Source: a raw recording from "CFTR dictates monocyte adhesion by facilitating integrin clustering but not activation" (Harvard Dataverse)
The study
The authors ask how CFTR, the channel mutated in cystic fibrosis, affects monocyte adhesion and the integrins involved. Monocytes were filmed in a flow chamber on three experiment days, with or without the chemokine CCL2 and with 0, 10 or 50 µM CFTR inhibitor.

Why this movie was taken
It is one of several fields without inhibitor and, judging from the folder label, without CCL2, filmed on 2022-09-14. The paper describes a chamber coated with P-selectin and ICAM-1; this run is labelled '5P10I'. The cells' source is not recorded for this assay; other folders use human blood monocytes. 'Rolling' names the assay, not each cell's behaviour. The image is greyscale transmitted light with DIC-like relief; nothing is fluorescent and integrins cannot be seen. Dark bands at top and bottom appear to be channel walls. Flow is right to left (inferred). Every third raw frame is shown: 200 frames, 0.3 s apart, 0 to 59.7 s, with about 0.97 µm per pixel (inferred). Contrast is fixed, without registration or shading correction. The whole image shifts a few pixels between 12 and 15 s, probably a stage or focus adjustment. Shear stress and time since flow began are unknown.

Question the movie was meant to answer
How do monocytes behave on this surface under flow without CCL2 or CFTR inhibitor?

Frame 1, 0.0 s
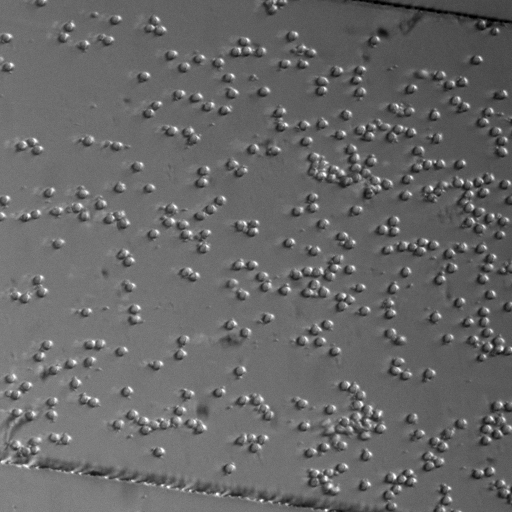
Monocytes are lying on a coated chamber floor that stands in for an inflamed vessel wall. In leukocytes generally, PSGL-1 on microvillus tips catches P-selectin through bonds that form and break quickly, so flow rolls the cell along instead of sweeping it away. ICAM-1 is the ligand for the β2 integrins LFA-1 and Mac-1, which hold poorly while bent and inactive. CCL2, acting through CCR2, normally drives talin and kindlin to switch integrins toward high affinity and arrest the cell. With neither CCL2 nor CFTR inhibitor here, the movie tests how far selectin capture and basal integrin activity alone can hold monocytes against flow.

Several hundred cells have already accumulated, so capture or settling began before filming. Nearly all are round and compact, without broad lamellae, so they have not visibly spread or polarised for crawling. Many sit in pairs, strings and clumps, more densely toward the presumed upstream side. Secondary capture, in which an adherent leukocyte catches passing ones through PSGL-1–L-selectin bonds, could build such groups, but so could aggregates that arrived intact. Small bodies attached to some cells are possibly platelets or debris. A single frame cannot separate rolling, firmly arrested and merely settled cells; displacement under flow will.

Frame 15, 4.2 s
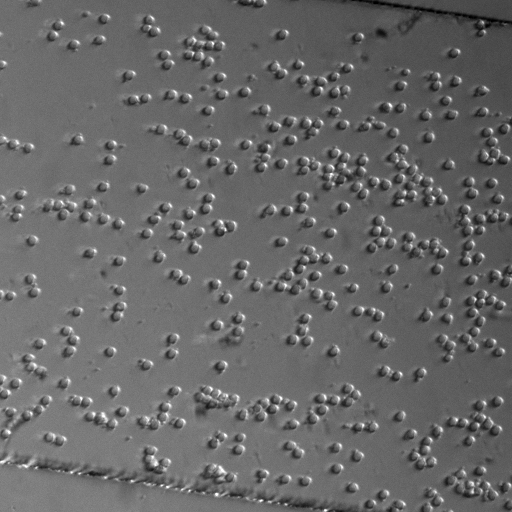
The monocytes are held loosely, and most are not arrested: they have travelled downstream while marks on the chamber floor stayed put. Most isolated cells that can be followed covered about 5–20 µm in 4.2 s, with a median near 2 µm/s and few above 6, slow enough for selectin-mediated rolling. Isolated cells at different speeds argue for bonds braking each cell to a different degree rather than simple passive drift, though rotation is not resolved and the shear is unknown. The likely brake is repeated P-selectin–PSGL-1 bond breakage at the rear and formation at the front. A few cells do not move measurably, among them a lone cell in the lower half and a pair on the upstream side of the upper half; round shapes and continued travel of the rest give no sign of general integrin arrest.

Some clumps move much faster, at tens of µm/s, including one near the lower channel wall, and a travelling group ran into slower cells near the upper wall. Stacked cells probably catch more drag per floor contact. Such collisions, besides the explanations given earlier, can enlarge clumps.

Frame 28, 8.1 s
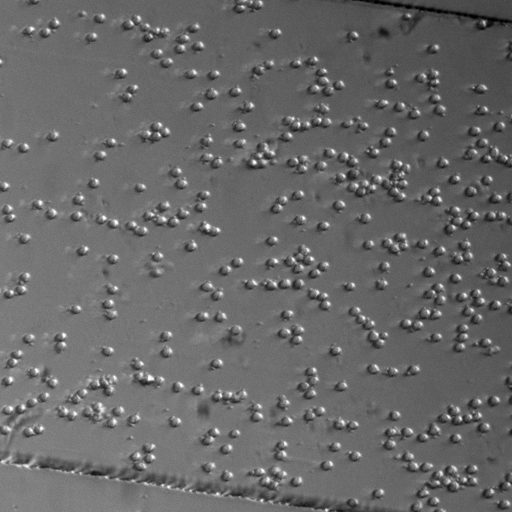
The monocytes keep sliding downstream in a brake-and-slip pattern, as expected if few, short-lived bonds hold each cell. One isolated mid-channel cell in the upper half crept only a few µm until about 5.4 s, slipped roughly 20 µm within 0.3 s, then crept only about 5 µm more by 8.1 s. Rapid loss and reformation of P-selectin bonds probably underlies this, though a passing disturbance in the flow could contribute. A few cells advanced only about 2–4 µm in 3.9 s, and the lone lower cell and the upstream pair again not measurably; they are perhaps held by more selectin bonds or some basal integrin engagement.

Cell–cell contacts are also weak. A stacked clump overtook slower cells and left at least one behind, and the packed group near the upper wall loosened. Near the lower wall, a fast clump merged with a slower group by 6.0 s; by 6.9 s most had gone, leaving a few cells. A defocused pair appearing at 8.1 s probably travels above the floor. A focus change after about 5 s makes projections clearer, so they are not evidence of spreading.

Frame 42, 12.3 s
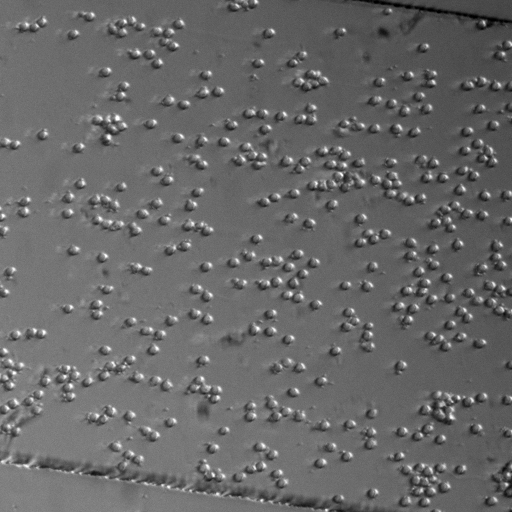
The monocytes are still being braked rather than arrested, and bond turnover now sorts neighbouring cells by speed. Most followable single cells advanced about 5–15 µm in 4.2 s, roughly 1–4 µm/s. In mid-channel, a trailing cell moved about 25 µm while the one ahead moved only about 7, narrowing their gap. Cells exposed to similar flow therefore probably differ in how many bonds they hold, perhaps through PSGL-1 density or uneven P-selectin. A lone cell in the lower half stayed within about 1 µm throughout, supporting a small, strongly held minority; selectin bonds, basal integrin engagement or nonspecific sticking could each explain it.

Groups assemble by collision and come apart again. A crowded upstream group packed together by 9.6 s and split by 10.8 s, part of it moving on while the held pair in its midst stayed in place. A fast clump ran into slower cells ahead by about 9.6–10.2 s. Such reversibility argues for weak cell–cell bonds. Cells look broader at 8.7–9.6 s because of focus, not spreading.

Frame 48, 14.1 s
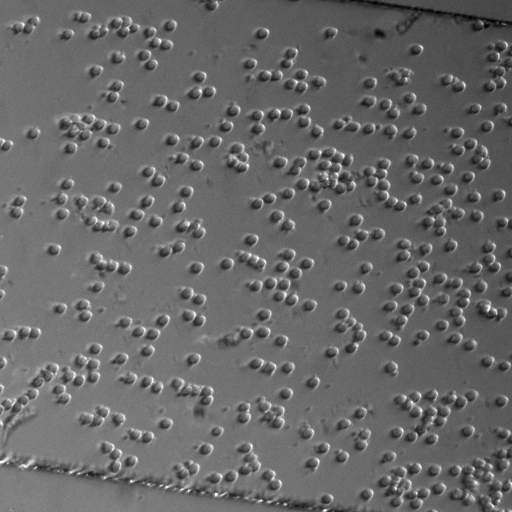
The chamber floor is re-catching monocytes from travelling clumps, and a clump that gains floor contacts opens out. Toward the upstream side in the lower half, cells packed or stacked at 12.3 s fanned into a looser, branching group by 14.1 s, so contact with P-selectin probably competes successfully with weak cell–cell bonds. Drag that differs between cells could also pull them apart. A clump near the presumed downstream side of the upper half spread similarly while moving on. In the central crowd, however, a piled cluster moved roughly 25 µm while cells just ahead moved only about 10, so clumps still re-form when faster cells meet slower ones.

After subtracting the whole-image shift of roughly 2–3 µm, most isolated cells advanced only about 2–5 µm, or 1–3 µm/s. The lone cell in the lower half and the pair beside the central crowd moved no more than the image itself, again consistent with a strongly held minority. The broader outlines from 13.2 s follow a focus change and give no evidence of spreading.

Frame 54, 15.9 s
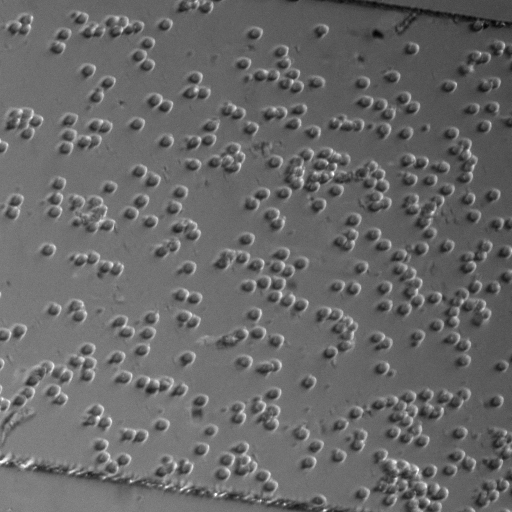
The floor can stop a moving clump within a fraction of a second, so braking is patchy and the slips between captures are brief. A stacked group on the downstream side of the upper half broke forward by roughly 50 µm between 14.1 and 15.0 s, left several cells behind, then slowed sharply beside a slow single cell, still partly clustered. Its fast phase was probably travel with few floor bonds, ended by new P-selectin contacts; bumping the slower cell may have helped.

Near the lower wall, a piled upstream group behaved similarly, advancing slowly at first, then lurching onto a slower group by 15.9 s, where the monocytes are now heaped. Just above it, the fanned group let out a file of cells downstream, as expected if its leading cells regain floor bonds one by one.

Followable single cells meanwhile kept to roughly 1–4 µm/s, still round, so selectin-like braking persists without a visible shift to arrest.

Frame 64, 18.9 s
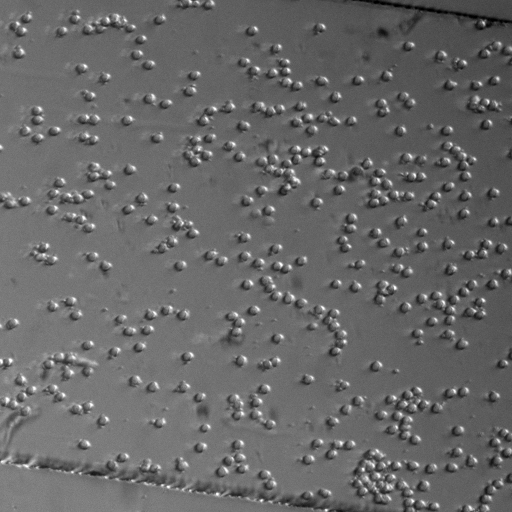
The floor is turning piled monocytes back into single layers, which fits P-selectin contacts outcompeting loose cell–cell contacts. The central heap unfolds between 15.9 and 18.9 s into branching chains of separately resting cells, and a heap on the downstream side opens into short files. Sharper focus makes cells look smaller and gaps clearer, but the cells have also rearranged.

In the upstream half, blurred cells, probably riding above the floor over slower neighbours, appear at about 17.4 s. By 18.0 s a row has joined the group ahead, and another blurred cluster at 18.3 s is sharp by 18.9 s, suggesting landing and recapture. The heap near the lower wall moves on only about 20–25 µm and packs more tightly, with a string of cells trailing behind it.

Floor marks shift about 4 µm upstream with the refocus; after allowing for this, most followable single cells still advance at about 1–4 µm/s. They remain round, with no sign of a general switch to firm arrest.

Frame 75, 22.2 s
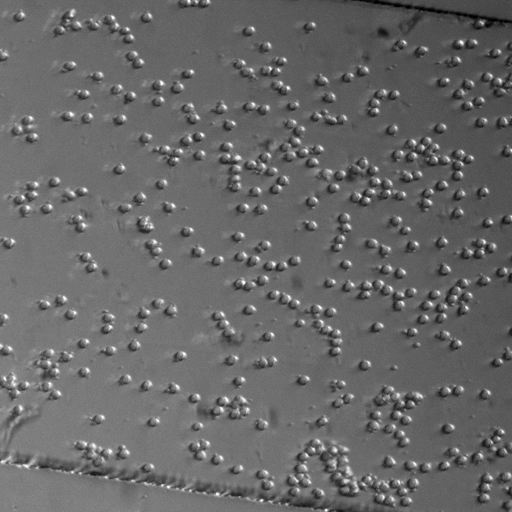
The floor keeps catching what the clumps release, and the large heap near the lower wall is now coming apart. Between 18.9 and 22.2 s its leading cells advance by about 70 µm while those behind move less far, stretching a compact patch into an open arch with a trailing crowd. Uneven P-selectin braking within one group would do this, though drag that differs with stacking could contribute. The central chains show both sides of the cycle: they pile up and blur by 20.1 s, then unfold by 22.2 s with a file of separate cells at their leading edge.

Capture also seems to act on single cells. In mid-channel, one monocyte leaves a small group, blurs, slips about 30 µm between 19.8 and 20.4 s, and is braked again. Most isolated cells still advance at about 1–4 µm/s, while one at the end of a chain stays within about 1 µm. It is the lone lower cell seen in place since the first frame. None has visibly spread.

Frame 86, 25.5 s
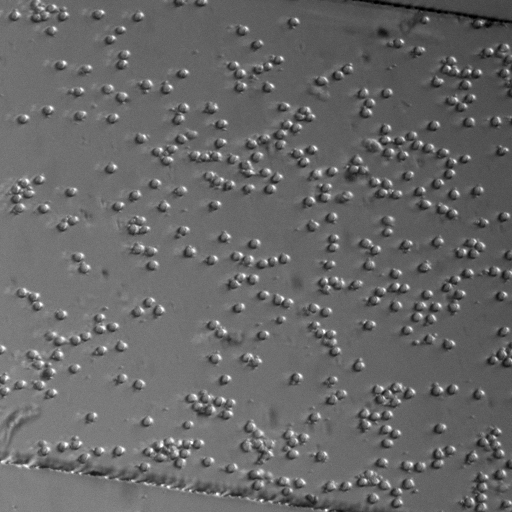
The floor is splitting one runaway clump and braking its parts separately, so adhesion is being decided locally rather than by the clump as a whole. The arch near the lower wall blurs by 22.8 s, as if its cells lift or speed up, then stretches downstream by 23.4 s. Its leading cells move at over 100 µm/s and pile onto a slower trio by 24.0 s; by 25.5 s this mixed heap lies as a flatter, mostly single-layer patch. Two fragments stay behind, the middle one slowing. Few floor bonds per piled cell, then new P-selectin contacts, probably explain the lurch and recapture, though collision with slower cells also helps.

Followable single cells still advance at about 1–4 µm/s. The held cell at the chain end has not measurably moved, while chain neighbours slid roughly 5–10 µm, so it is anchored to the floor independently of them. Selectin bonds alone, basal integrin engagement or nonspecific sticking remain possible.

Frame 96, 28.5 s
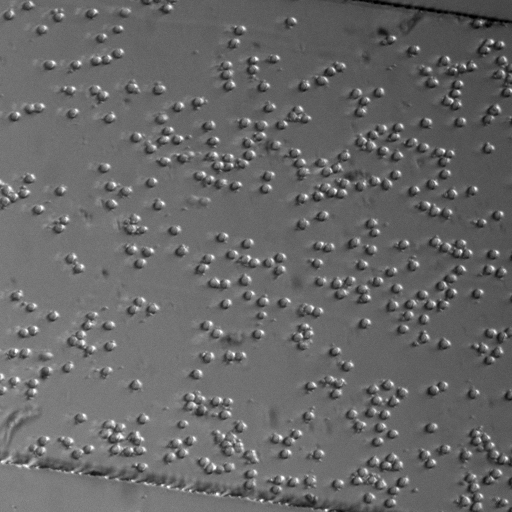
The floor is still sorting monocytes into held and released, now within the patch re-caught near the lower wall. By 26.1 s its leading cells fold into a tall pile and pull away from about five cells that stay nearly in place. The pile's front travels roughly 35 µm more by 28.5 s while those cells creep about 5–10 µm, and from 27.0 s the pile settles into broad, mostly single-layer rows. So re-caught cells are not locked down, probably because their bonds to P-selectin stay few and short-lived. The fragment behind gains a chain of upstream cells by 26.1 s, then breaks from most of it by 27.6 s, another sign of weak cell–cell contacts.

A short mid-channel row shows release and capture cell by cell. One cell leaves its front, is blurred at 26.4 s, and probably joins a small group more than 50 µm ahead by 26.7 s. The next slips about 25 µm by 27.0 s, then slows to roughly 2 µm/s. Floor capture is the likely brake on the second, since it stops clear of its neighbours. Most other isolated cells, still round, advance at about 1–4 µm/s.

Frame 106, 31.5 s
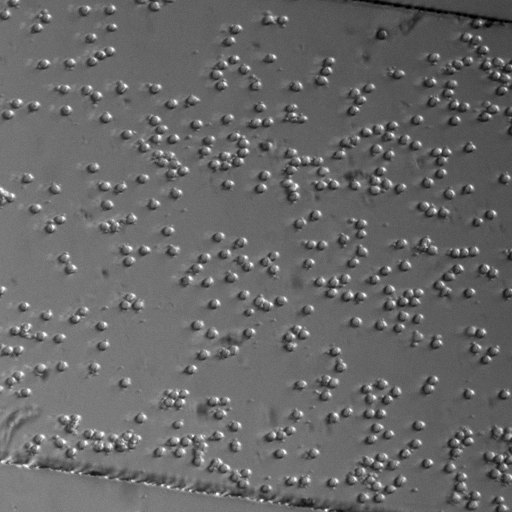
Cell–cell contacts and floor braking are still pulling clumps apart, most clearly near the lower wall. From 29.1 s a few cells on the upper side of the re-caught patch pile up, and by 30.6–30.9 s they have separated from its rows, moving roughly 40–45 µm overall. At about 30.9 s they run onto a lone monocyte that had crept only a few µm. It is then absorbed into their small pile, which slows at first contact, so collision may have helped the floor brake it.

The group just upstream also divides: its leading six or so cells string out, travel about 20 µm and repack by 30.6 s, while the trailing cells advance only about 2–3 µm. Uneven bond numbers, or drag on stacked cells, could explain the split.

Most followable single cells advance at about 1–4 µm/s. The held cell below mid-channel stays within about 1 µm while its neighbour slides about 7 µm, so the held minority persists. Cells remain round, without visible spreading or widespread arrest.

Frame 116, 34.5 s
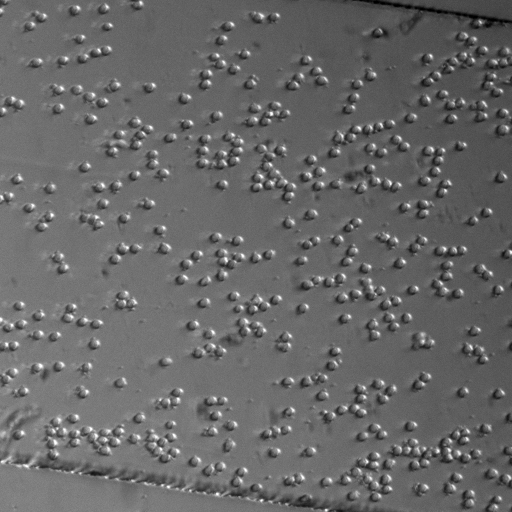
Monocytes arriving in fast clumps are again caught where they meet slower cells and the floor. Near the lower wall at the upstream side, a piled clump lurches forward after about 32.1 s, strikes a slowly moving group by 33.0 s and opens by 34.5 s into a long, mostly single-layer file, whose front lies roughly 60 µm downstream of the group's. Cells moving from stack to floor probably gain P-selectin bonds as drag falls, but the slower cells may also act as an obstacle or as partners for secondary capture.

Capture remains reversible. Farther up, a blurred group reaches a slow cluster at about 33.6 s, then part moves on and piles onto a slow pair by 34.5 s. On the downstream side, a compact mid-channel group divides after 33.9 s.

Most isolated cells still creep at about 1–4 µm/s. The held cell below mid-channel stays within about 1 µm while its neighbour slides roughly 9 µm, without visible spreading; it has now kept its place for over half a minute.

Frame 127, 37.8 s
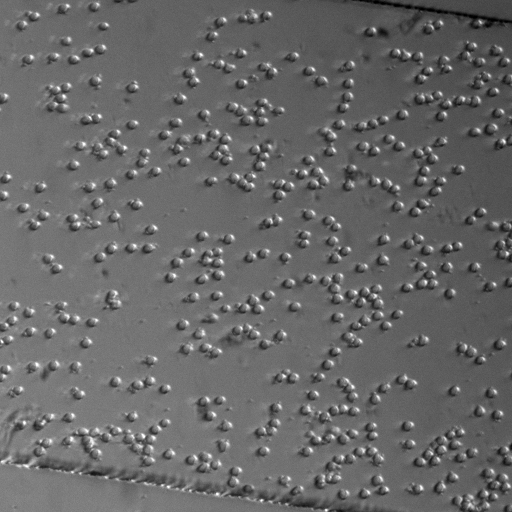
Monocytes still trade cell–cell contacts for floor contacts, and a slowly creeping cell can now be seen withstanding traffic. Below mid-channel, cells of an upstream group pile against a monocyte that creeps only about 5 µm in 3.3 s. One gets past it between about 36.6 and 37.8 s and separates downstream, while the creeping cell is not carried along. Its floor contacts therefore outlast these cell–cell contacts, and touching it does not reliably capture others. In the upper half, the held pair stays within about 1 µm as neighbours slide roughly 13–19 µm. Many selectin bonds, basal integrin engagement or nonspecific sticking could explain that hold.

Near the lower wall, the recently opened file is not secure: its front rushes onto the group ahead by 35.1 s, and the mixed heap unfolds into open arches by 37.8 s. Farther downstream, a dense crowd also loosens into chains, consistent with re-braking through P-selectin. Most other single cells creep at about 1–4 µm/s, still round.

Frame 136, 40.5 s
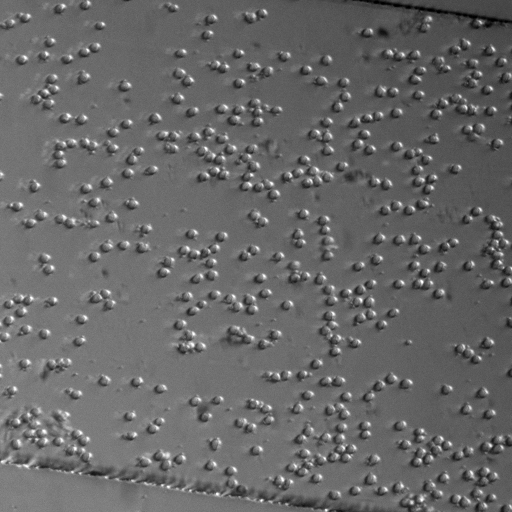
The floor is still catching runaway groups, and one slip-and-capture can be followed from start to finish. Below mid-channel, several cells on the upper side of the upstream crowd pile up and blur by 38.7 s, as if partly off the floor. They travel roughly 60 µm in about a second, reach a slowly creeping file, and open by 40.2 s into a short arc that then moves little. New P-selectin contacts probably brake them, but contact with the file may also help. A small stack toward the downstream side likewise flattens into separate cells.

Near the lower wall, the arches at 37.8 s prove only briefly secure: their front advances after about 39 s, and a trailing part rushes into it by 40.5 s, making one dense patch.

Most isolated cells advance at about 1–4 µm/s. The pair in the upper half has not measurably moved since the first frame, so a held minority persists. Cells remain round, without visible spreading or a general shift to arrest.

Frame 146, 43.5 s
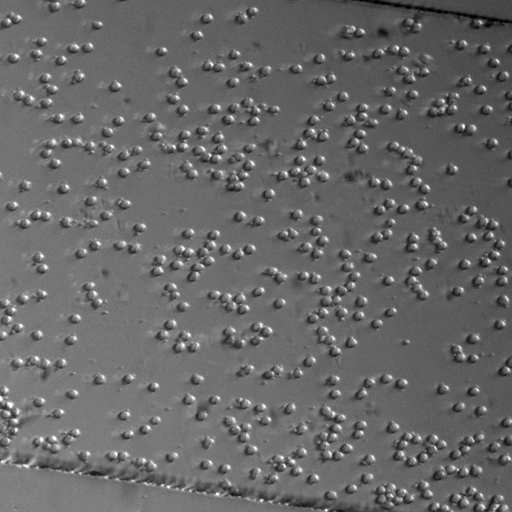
The floor and neighbouring cells still catch freely carried monocytes, and one fast traveller now shows how strong the braking is. Below mid-channel, a blurred cell apparently leaves the top of a small stack, crosses open floor at well over 100 µm/s by 41.1 s, and probably joins the downstream group by 41.4 s. Most followable single cells creep at about 1–4 µm/s, so the floor slows them many-fold. P-selectin bonds are the likely brake, but the group may have caught this cell.

A short file lower down folds up, reopens by 42.0 s and splits by 43.5 s, its leading end having advanced roughly 20 µm and the rest much less. Near the lower wall, most of the dense patch rushes downstream and several trailing cells drop behind, again showing weak cell–cell contacts.

Two upstream neighbours stay within about 1 µm, so the held minority persists. Cells remain round, without visible spreading.

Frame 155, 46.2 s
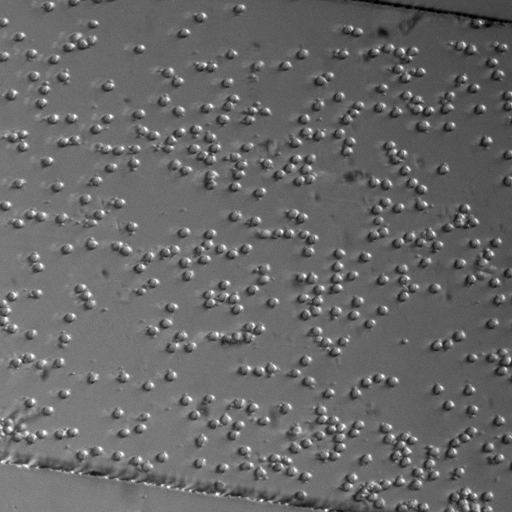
The floor releases and re-brakes neighbouring monocytes independently. Below mid-channel on the upstream side, two cells break away from a held monocyte by 43.8 s, the faster slipping roughly 15 µm in 0.3 s, then slow to about 2–3 µm/s. The held cell stays within about 1 µm throughout. Rapid loss and reformation of P-selectin bonds probably explains the slip; selectin bonds, basal integrin engagement or nonspecific sticking could hold the other.

Lower down, an open ring folds by 45.0 s as its trailing cells rush onto barely moving leaders, then flattens into a compact patch by 46.2 s. The slow cells may act as an obstacle before new floor contacts form. In the upper half, a clump instead stretches into a chain, its front advancing about 30 µm and its rear less than 10.

Most followable single cells creep at about 1–4 µm/s, with a few faster ones reaching about 16. Two neighbours in the upstream half, the pair in place since the start, still have not moved measurably. Cells remain round, without visible spreading or a shift to arrest.

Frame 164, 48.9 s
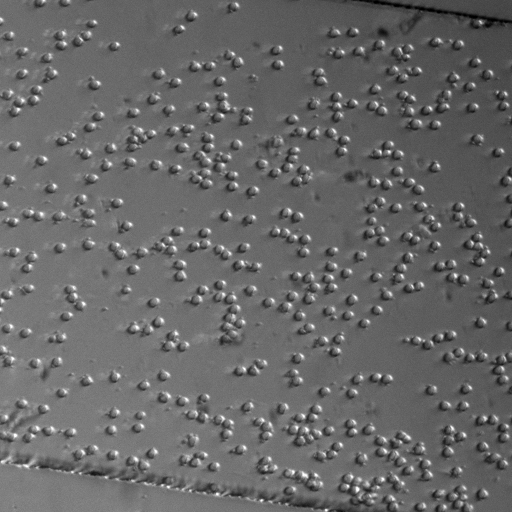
The floor is still re-braking monocytes that arrive in fast groups, and unwinding each group as it slows. Toward the upstream edge below mid-channel, a clump rushes onto a slowly creeping cell by 46.8 s, then opens by 48.9 s into a short file. Just above, blurred cells, probably riding over the floor, reach slower neighbours by 46.8 s and have separated into two loose pairs by 48.9 s. New P-selectin bonds probably brake both groups, with the slower cells as obstacles. Nearby, a fourth cell joins a creeping trio by 48.0 s and is at its front by 48.6 s, while the trio averages only about 6 µm/s; its origin is not resolved.

The pair in the upstream half still stays within about 1 µm while a nearby cell slides roughly 8 µm. Having kept its place since the first frame, it has now been anchored for almost 49 s, far longer than most pauses, but selectin bonds, basal integrin engagement and nonspecific sticking remain possible. Most other single cells creep at about 1–4 µm/s, a few near 10, still round.

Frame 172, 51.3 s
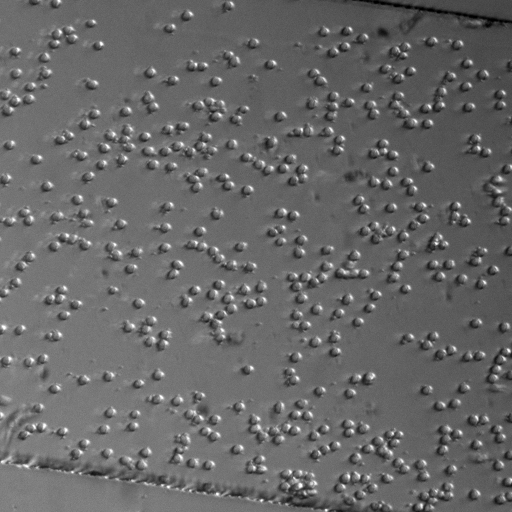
The floor holds one monocyte while flow strips its companions away, so holding is decided cell by cell. Below mid-channel, a small group creeps until an upper cell blurs, probably lifting partly off the floor, at 50.1 s. By 51.0 s its leading cells are gone and a faint streak runs downstream from the group's former place, probably the departing cells. The trailing cell stays and averages only about 2 µm/s. Its P-selectin bonds probably outlasted the weak cell–cell contacts.

Other groups are again caught in traffic. Near the lower wall, upstream cells rush onto a slower file and form a dense heap by 51.0 s that has not yet opened. Just upstream of mid-channel, a row slips roughly 30 µm between 51.0 and 51.3 s, reaching a slow cell.

The upstream pair stays within about 1 µm while a neighbour slides about 5 µm, extending its hold to 51 s. Most other single cells creep at about 1–4 µm/s, a few at 13–19, still round.

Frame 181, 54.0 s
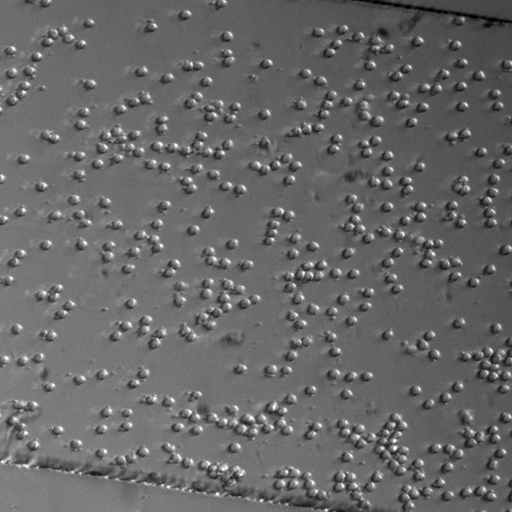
The floor anchors individual monocytes firmly enough to withstand whole arriving groups. At the upstream side of the lower half, an arriving column closes on a slow file and packs by 53.4 s into a patch of about a dozen cells, mostly one layer deep, while the file's front cell advances only about 2 µm. Selectin bonds, basal integrin engagement or nonspecific sticking could hold it.

The mid-channel row also splits: its leading cells reach the group ahead by about 52.2 s and lie flatter by 54.0 s, while its two trailing cells creep. The heap near the lower wall opens by 53.1 s, then its front piles up and breaks away.

One monocyte slips past a small body that was already on the floor before the cell reached it, then slides on and leaves it behind. The body, possibly a platelet or debris, therefore has its own floor contact and did not detach from this cell.

The upstream pair remains within about 1 µm, extending its hold to 54 s. Most isolated cells creep at about 1–4 µm/s, a few near 12, still round.

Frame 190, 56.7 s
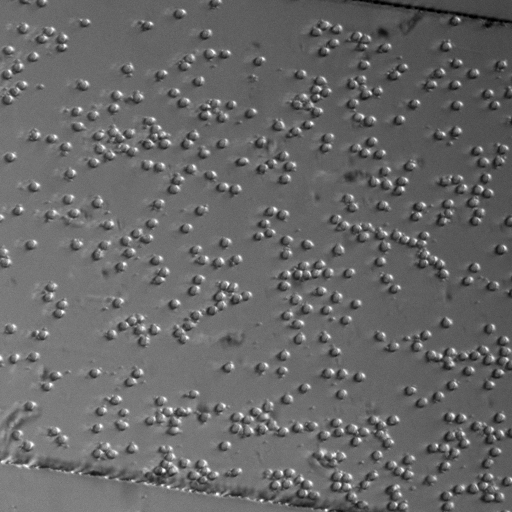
The floor keeps holding some monocytes while others break past them, so anchoring a cell does not anchor its group. In the patch upstream in the lower half, about four cells surge ahead between 55.8 and 56.4 s; a cell remains within about 3 µm of the held front cell's position, so it was probably passed rather than carried along.

Nearer the lower wall, a dense column divides. A lower pile rushes roughly 35 µm by 54.9 s, then slows, while other cells spread into a slowly creeping row. Uneven P-selectin bonding, or greater drag on the pile, could separate them. Farther downstream, the front of a long file blurs and piles up by 54.6 s, then opens into a mostly single-layer group by 55.8 s, again suggesting recapture. In the upper half, the central row instead folds onto slower cells ahead by 56.4 s.

The upstream pair stays within about 1 µm, a hold of nearly 57 s. Most isolated cells creep at about 1–4 µm/s, a few at 13–17, still round, without visible spreading.

